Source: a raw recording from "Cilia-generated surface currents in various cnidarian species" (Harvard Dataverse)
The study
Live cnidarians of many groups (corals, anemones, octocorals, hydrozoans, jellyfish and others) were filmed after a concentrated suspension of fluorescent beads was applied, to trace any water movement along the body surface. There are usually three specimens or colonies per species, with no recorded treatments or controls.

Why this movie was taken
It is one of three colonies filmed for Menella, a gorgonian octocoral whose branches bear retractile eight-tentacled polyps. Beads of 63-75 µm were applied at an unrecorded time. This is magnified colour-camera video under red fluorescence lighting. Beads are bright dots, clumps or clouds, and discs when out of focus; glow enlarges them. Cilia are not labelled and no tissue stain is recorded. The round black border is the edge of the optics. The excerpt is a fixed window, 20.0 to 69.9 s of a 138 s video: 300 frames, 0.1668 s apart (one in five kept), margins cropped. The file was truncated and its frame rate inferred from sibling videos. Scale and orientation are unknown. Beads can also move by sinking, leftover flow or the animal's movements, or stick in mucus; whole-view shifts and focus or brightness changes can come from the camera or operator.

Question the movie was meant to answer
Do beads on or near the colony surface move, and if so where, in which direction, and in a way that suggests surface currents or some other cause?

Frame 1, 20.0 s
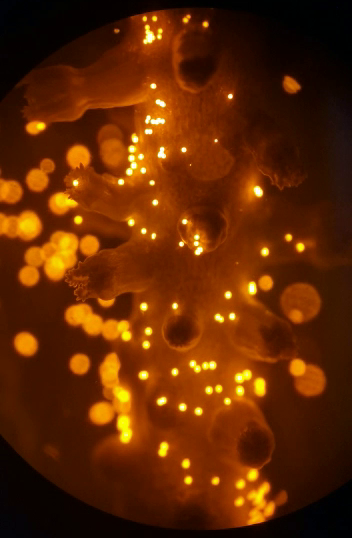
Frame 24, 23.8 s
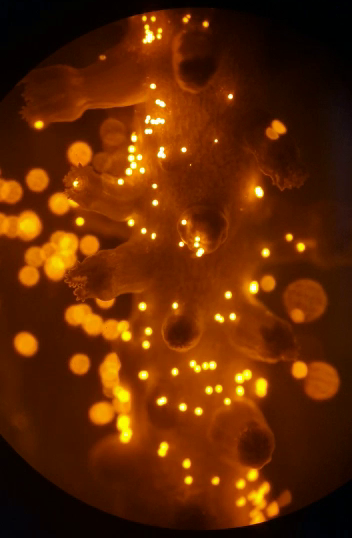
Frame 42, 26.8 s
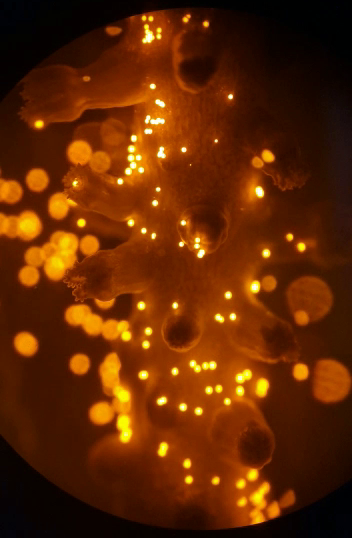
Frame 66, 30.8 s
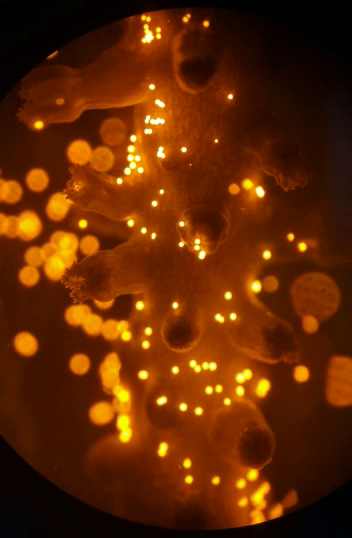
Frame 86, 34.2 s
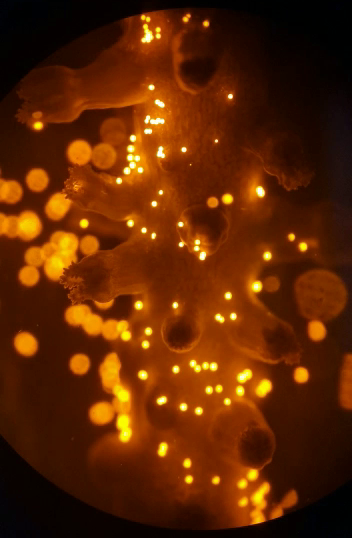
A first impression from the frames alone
Suspended beads far apart share a slow rotation of heading, so the water above the colony veers as one body. Seen in frames: the soft-focus pair first travels steeply along the branch, then turns until it moves almost straight across it by about 45 s. The bead over the uppermost side-facing polyp turns in the same sense over 20-38 s. The bead beside the first contracting polyp drifts outward and along the branch, then inward, and after about 48 s inward with the along-branch component reversed. The late sharp beads at 60-70 s have that same reversed component. Headings the notes treated as differing therefore partly fit one time-varying flow. The late beads still move at a pace broadly like the early ones, so simple decay of leftover stirring is not obvious. Inference: a slowly turning eddy, convection cell or slosh in the dish dominates suspended beads. A steady ciliary pump would be expected to give fixed directions at fixed places. Depth differences between beads remain a caveat.

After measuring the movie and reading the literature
Drifting beads curve, but not all together
Beads drifting in the water around a sea fan branch bend along separate paths, and at any one moment distant beads usually head in very different directions, so the water is not turning as one body.

No dead-branch or lamp-off control exists, depth is not measured, and only 50 of 138 s could be studied. What drives the water is therefore untested. What can be tested is whether the water above the branch veers as one body. It does not.

The individual paths are largely as the first reader saw them. The soft-focus pair descends steeply, then bends until it crosses the branch almost sideways, turning clockwise by about 65 degrees between 21 and 43 s. The bead over the uppermost polyp bends the same way, and the bead beside the contracting polyp goes out, then in, then in and up. The scene is steady to about 2 pixels.

A shared rotation would make distant beads agree at each moment. Instead, 105 of 141 distant simultaneous track pairs differ by more than 60 degrees and 20 of 141 by less than 30; fast beads alone give 45 and 12 of 70. Of 21 moving beads, 8 turn clockwise, 7 the other way and 6 hardly turn. The mean heading of fast beads stays near leftward in 9 of 10 five-second bins, although some bins hold few beads. Time predicts a left-out bead's heading no better than a constant. The movie is a projection of several depths; that could explain the disagreement between beads, but it too means the water is not one body.

Place does better, less securely. Near simultaneous beads agree within 30 degrees in 10 of 13 pairs, and beads with similar defocus passing the same place more than 6 s apart in 9 of 10. In the pair, the rear bead turns later, at about the place where the front one turned. Yet place beats time in 24 of 32 tracks with an interval that includes zero, colony #3 supports it and colony #2 contradicts it. I put spatial and depth structure as the main cause in this movie at about 65%. Some change in time is plausible: a region in colony #3 reverses between about 43 and 81 s.

The pair stays visible in front of the sharp branch while its discs grow, then speeds up. That it rises into faster water is inference from one pair.

The nearest paper, which I opened, is the source study: it reports no surface currents in Menella and filmed after the water had settled. The first reader's non-ciliary inference agrees with it; a steadily turning body of water is not supported. What remains is ordinary: suspended beads still travel above these colonies, and should not be pooled with beads on the surface.

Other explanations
1) Whole water veering together (the finding). For: #2, #0/#49/#52 and #41 all turn clockwise. Against: 105 of 141 far pairs differ by >60 deg; 8 of 21 clockwise; mean heading of fast beads does not rotate. About 3%.
2) Unsteady flow on top of spatial structure. For: 5 of 17 same-place pairs in this movie differ by >60 deg (all 5 with different defocus); in colony #3, 8 of 27 same-place similar-area pairs differ by >60, and near (90,277) heading goes from 128 at about 43 s to -90 at about 81 s (a check prints these 20 s early); #41 itself reverses. Against: disc area does not give the sign of depth, so depth is not excluded. About 50% as a contributor, not exclusive with the best explanation.
3) Surface ciliary pumping. For: fixed local headings would look alike. Against: the source paper reports no surface currents in Menella; branch patch shifts at most about 2 px in 50 s. About 2%.
4) Sinking alone. For: bead density 1.09 g/cm3. Against: headings diverge and the pair is inferred to rise. About 5%.
5) Polyp contraction moving #41. For: it speeds from 1.2 to 6 px/s across and after the 43-50 s contraction. Against: inward drift is present at 40-45 s. About 30%, that bead only.
6) Camera, projection or tracker. Camera shift excluded. The image is a 2-D projection: layers at different depths can make simultaneous headings differ, which still argues against one body. Mislinks are possible, but headings are visible as colour-time streaks.

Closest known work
Nearest: PMC13111671 (opened): same dataset and genus, reports no surface current in Menella; differs in not analysing off-surface drift in the passages read. PMC7200650 (opened, passages): stationary ciliary vortices 200-500 um across near a stony coral, absent with cilia arrested, when flow is parallel to the surface; differs in animal, imposed current and scale. PMC12377810 and PMC13319206 (abstract openings only): flow toward pulsating corals; ciliary flow on black corals. Left as new: nothing biological, only a description of passive-looking drift in these excerpts.

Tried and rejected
Against my own reading: place over time is not significant here (24 of 32 tracks, interval -1 to 43 deg; fast beads 15 of 28, -4 to 27); colony #2 contradicts it (8 of 23; 6 of 9 near simultaneous pairs differ by >60 deg; 1 of 19 same-place pairs agrees within 30); 5 of 17 same-place pairs here differ by >60 deg; place still leaves 40-52 deg of error. My earlier wording that time is worse than a constant is narrowed to no better (53 vs 51 for fast beads). Rejected data: small glow changes of attached beads (speed and path cuts); a poor disc fit at 26.5 s in a check (pair test rerun after 27.5 s); #83 at 57 s (-38 deg) is probably a mislink. A check search found nothing relevant on convection in lit dishes. Excerpting: a slower whole-dish change over 138 s could be missed, and frames are one in five, but the counts within 50 s do not depend on it.

